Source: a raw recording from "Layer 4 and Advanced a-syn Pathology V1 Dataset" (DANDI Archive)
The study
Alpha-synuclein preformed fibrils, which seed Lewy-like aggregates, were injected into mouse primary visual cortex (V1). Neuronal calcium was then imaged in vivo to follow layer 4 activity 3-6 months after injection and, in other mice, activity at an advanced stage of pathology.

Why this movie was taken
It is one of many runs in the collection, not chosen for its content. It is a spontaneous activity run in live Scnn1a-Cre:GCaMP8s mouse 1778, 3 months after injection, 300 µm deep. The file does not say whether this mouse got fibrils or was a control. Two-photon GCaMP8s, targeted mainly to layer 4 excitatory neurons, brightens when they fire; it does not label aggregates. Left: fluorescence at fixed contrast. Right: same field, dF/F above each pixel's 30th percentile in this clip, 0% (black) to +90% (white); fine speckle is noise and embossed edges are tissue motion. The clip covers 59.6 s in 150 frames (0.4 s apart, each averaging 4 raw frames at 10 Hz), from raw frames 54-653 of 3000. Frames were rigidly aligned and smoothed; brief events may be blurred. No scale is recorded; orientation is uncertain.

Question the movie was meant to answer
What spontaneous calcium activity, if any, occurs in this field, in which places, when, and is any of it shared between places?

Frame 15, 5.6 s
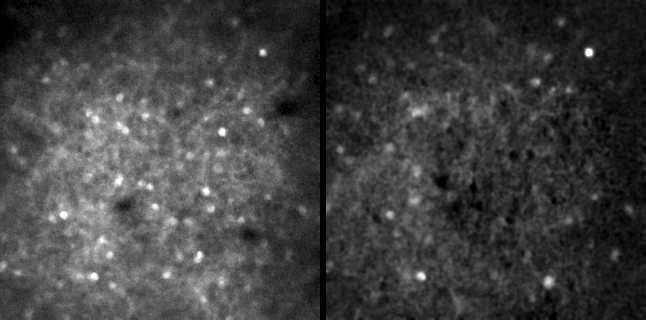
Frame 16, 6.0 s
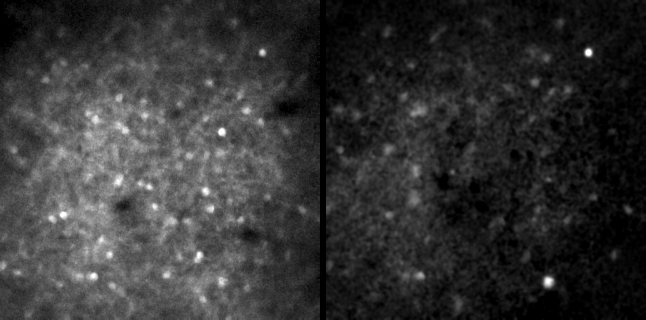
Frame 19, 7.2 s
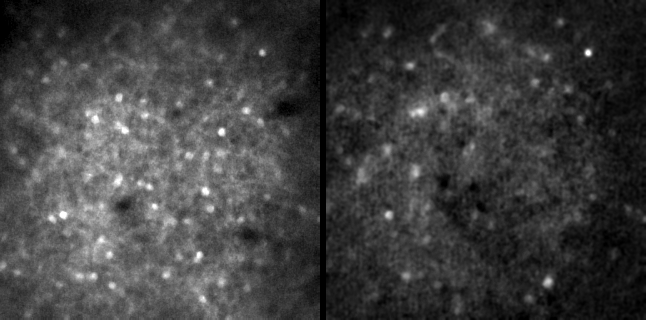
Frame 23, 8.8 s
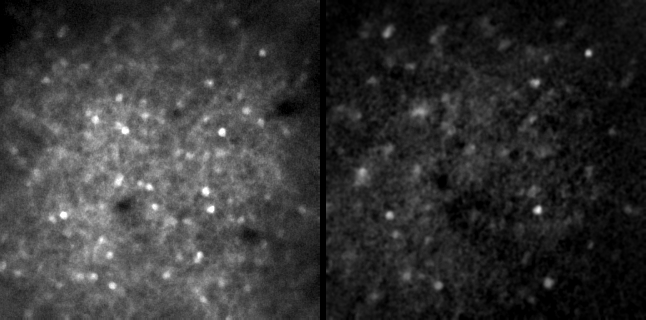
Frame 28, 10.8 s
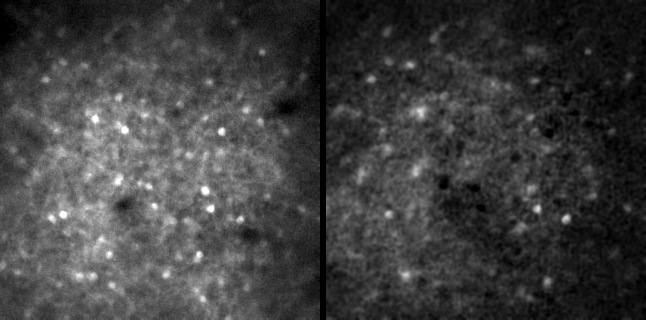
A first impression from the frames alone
Cells that look like central 'dips' early appear to be the same neurons that are active later, so a local group may switch state. Seen: compact, soma-sized spots fall below their own baseline at 5.6, 10.0-10.8 and 13.6 s, while neuropil and many far-side cells are raised. By eye in the close-ups, at least three of these spots match later-bright cells: one clear at 37.6 and 45.2 s, one at 25.2-28.8 s, and one at 27.2 s that probably belongs to the 48.8-54.4 s group. The cell bright at 25.2 s was also bright at 0.0-0.8 s, before its dip. Earlier notes left the dips as reduced firing or displacement. Inference: because baseline is each pixel's 30th percentile, a cell with tonic activity later would look negative while silent early. These cells may form a local group that is quiet when the wider network is active and active when it is quiet. Alternatively, a lasting focal change near 22 s brought them into better focus.

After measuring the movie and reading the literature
Dark spots are active cells, not state switch
Five of six examined neurons near a central blood vessel look dark early and are active at other times, but they do not switch together or oppose the wider network; a brighter background explains part of the darkness and real lows in individual cells probably explain the rest.

Tests that could not be run come first: the decisive one, neuropil-corrected traces over all 3000 raw frames, and a z-stack. This clip shows 60 of 300 s, one high-to-low transition, as clipped 8-bit pictures.

What is seen: five of six examined cells around the central vessel appear as dark holes early, and each hole lies on a bright layer 4 soma that is brighter at other times. Holes on cells are common in all five other movies. The first reader was right about this.

Most of these are not substantial falls. On unclipped soma-edge pixels all six cells are above baseline on median at frames 5-36, but the neuropil is 7-15% up, and the vessel lumen follows the whole field (r=0.93). A constant soma plus neuropil matches the edge level of four of six cells. That is not the whole story: in the cores, four of five dark cells are near zero more often than this model allows, clearly in A-lower (27 frames against at most 9) and narrowly in C and E. So some cells were really dimmer early. Early-dark bright cells are also more frequent near the centre, 2 of 6 against 1 of 46 (p=0.032), but the place was picked for its dips.

The proposed group switch came out against the tests. B, half of the 48.8 s pair, was never dark early. C and D brighten before 22 s. Only A is negative against far cells (r=-0.65), and it is zero after detrending; the group mean is positive, though slightly negative (-0.09) after neuropil regression. Choosing the five most late-dominant cells around any place gives a correlation with far cells as low as the centre's in 34% of places. Within-group correlation is higher than in random groups (0.33 against 0.22), which counts for a local link, but much of it is the one event at 46-55 s: A-lower/B drops from 0.52 to -0.33 without it, while A-lower/C stays at 0.58.

Could processing make it? Partly. The 30th-percentile baseline and the blacking-out of negatives turn a slight low into a hole, and a 60 s excerpt makes one slow trend look like a switch. Averaging four frames would not create it. Rigid alignment leaves a 0.1 px local shift, and soma widths are unchanged, so displacement or refocusing is unlikely as the main cause, though small axial motion is not excluded.

Coherent neuropil that somata follow only weakly is known in mouse V1 (PMC5519560). Nothing here can be tied to fibrils, as the mouse's treatment is unknown.

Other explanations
(1) Local group that switches opposite to the network: about 7%. For: A against the far-cell mean r=-0.65; five-cell residual correlation 0.33 exceeds the null 95th percentile 0.22, and detrended 0.32 exceeds 0.30; four cells (A-lower, B, C, E) correlate at 0.52-0.79 over the clip; dark bright-cells are concentrated centrally (p=0.032). Against: only 1 of 5 ROIs in a check is negative with far cells (others +0.08 to +0.51), and A's value is 0.00 after detrending; the group mean is positive, 0.25 raw and 0.64 detrended, though after neuropil regression it is -0.09 (11th percentile of null). Selection-matched test: central r=0.29 with far cells, 34% of places as low; late-dominance as strong in 10% of places. A-lower/B and A-lower/E fall from 0.52 and 0.61 to -0.33 and 0.15 without frames 115-142 (A-lower/C stays 0.58, B/E 0.50). Spatial clustering of late-dominant cells: p=0.03 in one test that may include duplicate peaks, p=0.59 on nearest-neighbour distance.
(2) Lasting focus change near 22 s as main cause: about 8%. For: central non-cell texture correlation drops from 0.97-0.98 between adjacent early segments to 0.94-0.97 across frame 54-63. Against: soma-width ratio median 1.001, named cells -1 to +3%. Needs a z-stack; not run.
(3) Sideways displacement: about 3%. Local shift 0.1 px; some hole edges look sheared at frame 26.
(4) Background and display alone, no somatic change: about 7%; a check is against it in 4 of 5 dark cells.

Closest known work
Nearest opened: PMC5519560, layer 2/3 mouse V1: neuropil fluctuations are highly coherent over at least 200 um and only weakly followed by somata. Same: shared background that individual somata do not follow. Differs: layer 2/3, OGB/GCaMP6s, visual stimuli. Left as new: nothing established; only an untested single-cell lead (A). 
PMC5823956 FISSA (opened): neuropil contaminates soma ROIs and simple subtraction can make negative transients; methods paper. 
PMC8643497 (opened): PFF-seeded mice have raised spontaneous activity in S1 layer 2/3 with no change in stationary pairwise correlation; other area and layer, no local switching group in the passages read. 
PMC6557841 (opened): network coupling differs among V1 cell types; not a patch of opposed excitatory cells. 
PMC10238096 (opened): behavioural-state signals in cholinergic/noradrenergic axons; background only. 
PMC13171287 (title/abstract only): soloists/choristers and ON/OFF states in macaque.

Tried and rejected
Anticorrelation with far cells, raw, neuropil-regressed, detrended and selection-matched: not supported. Clustering of late-dominant cells: conflicting, p=0.03 and p=0.59. Static brightness as sole cause: rho 0.00 here, -0.11 to -0.16 elsewhere. Constant soma as sole cause: fits 4 of 6 edge levels, rejected for 4 of 5 dark cores. Right-panel calibration: damping is negligible above 200 units of baseline, so it did not flatten these bright somata. Same field in the other two runs of mouse 1778: no match. Could not run: full 3000-frame raw traces, z-stack, behaviour.

